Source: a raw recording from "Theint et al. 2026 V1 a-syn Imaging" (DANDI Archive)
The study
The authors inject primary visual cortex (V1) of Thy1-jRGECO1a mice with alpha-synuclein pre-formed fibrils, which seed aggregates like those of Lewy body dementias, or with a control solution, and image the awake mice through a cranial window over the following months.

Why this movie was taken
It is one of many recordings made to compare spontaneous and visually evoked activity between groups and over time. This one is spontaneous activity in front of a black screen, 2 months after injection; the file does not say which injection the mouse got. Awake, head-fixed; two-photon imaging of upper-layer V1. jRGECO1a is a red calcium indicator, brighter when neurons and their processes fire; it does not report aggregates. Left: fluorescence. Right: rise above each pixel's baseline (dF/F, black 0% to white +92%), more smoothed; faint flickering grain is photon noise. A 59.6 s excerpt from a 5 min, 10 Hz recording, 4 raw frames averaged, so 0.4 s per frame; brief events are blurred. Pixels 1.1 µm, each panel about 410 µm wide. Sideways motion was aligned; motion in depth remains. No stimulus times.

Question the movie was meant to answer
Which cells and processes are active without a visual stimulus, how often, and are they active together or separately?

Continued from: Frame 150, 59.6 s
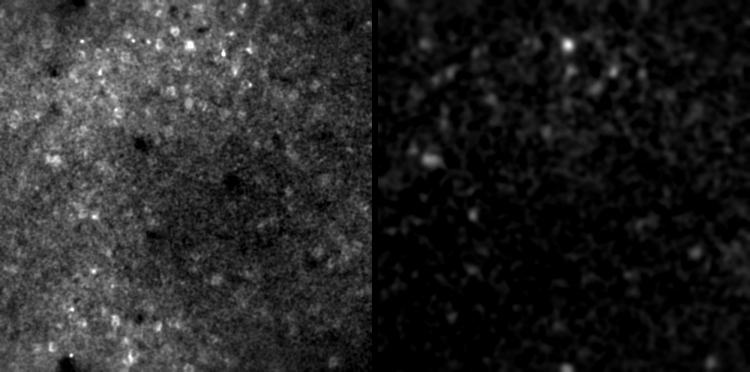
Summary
Pyramidal neurons in V1 fire without a visual stimulus, probably because recurrent, thalamic and state-related inputs keep moving them toward threshold. Spikes admit calcium, jRGECO1a brightens, and in Thy1-jRGECO1a lines the signal halves within about 110 to 180 ms once spiking stops (PMC6181368).

Here the network was sparsely active, and its active members kept changing. A local cluster and a distant pair were active at 0.0 s, but the cluster's members soon diverged. The neuropil rose by roughly 7 to 13% about a dozen times, at 2.8, 4.8, 6.0, 10.8, 13.6, 22.8, 26.0, 29.6, 33.6, 38.8 to 39.2, 42.0, 48.0 and 55.6 s, usually with more active somata, and fell into lulls such as 9.2, 24.0, 42.8 and 51.6 s. Single neurons also burst with little surrounding activity, as at 15.2, 17.6 and 32.4 s. The excerpt ended with a few cells firing at 59.2 to 59.6 s.

Shared drive probably brings many cells near threshold, while each cell's own inputs decide whether it bursts. The fast rises and collapses are compatible with jRGECO1a, and fine tissue structure stayed constant through them, so depth motion probably contributes little. The clear exception is 56.4 to 58.8 s, when the tissue was smeared sideways.

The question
The clearest active elements are somata, about 10 µm wide and many with dark nuclei; neuropil also rises, but individual dendrites or axons are not resolved reliably. Most strong events last 1.2 s or less. Most cells that fire do so once or a few times in the minute, but a few recur: a cell beside a vessel burst strongly at 7.2 to 8.8, 22.8 to 23.2, 28.8 to 29.2 and 36.8 to 37.2 s, and another fired in about seven episodes. One minute of 0.4 s averages cannot give firing rates, and quiet cells are easily missed.

Neurons mostly fire separately (15.2, 32.4 s), with brief, loose co-activity (10.8, 29.6, 48.0, 55.6 s) whose membership changes. Nothing identifies the injection or shows an effect of alpha-synuclein; neuropil swings of similar size occur in spontaneous recordings from two other mice of this dataset and from this mouse four months later.

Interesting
1. Neuropil and somatic firing usually rise together (the number of active somata follows the neuropil with a correlation of about 0.75) but can separate. At 36.0 s the neuropil was raised with only a few faint somata, while cells burst at 15.2, 17.6 and 32.4 s with neuropil at baseline. Neuropil signals are an aggregate of axons and dendrites, coherent over at least 200 µm in V1 (PMC5519560), so they may reflect incoming and distant activity more than local output. Moderate confidence; test with axon-targeted and soma-targeted indicators.

2. Some neurons recur in different company. One was active at 2.4 to 2.8, 14.8 to 15.2, 21.2 to 22.4 and 34.8 s; another around 11.6, 18.4, 21.6, 39.2 and 42.0 s, among others. They may be unusually excitable or receive strong private input. I am fairly sure each is one cell, but not of the cause. Test whether they stay active across the full recording and later sessions, then patch them.

3. Several tiny points stay bright in fluorescence throughout, with little dF/F. They could be indicator trapped in lysosomes, reported for jRGECO1a (PMC4846379) and for these transgenic lines (PMC6181368), or autofluorescent lipofuscin. Their persistence is clear, their identity a guess. Test with emission spectra, indicator-negative mice and LAMP1 staining.

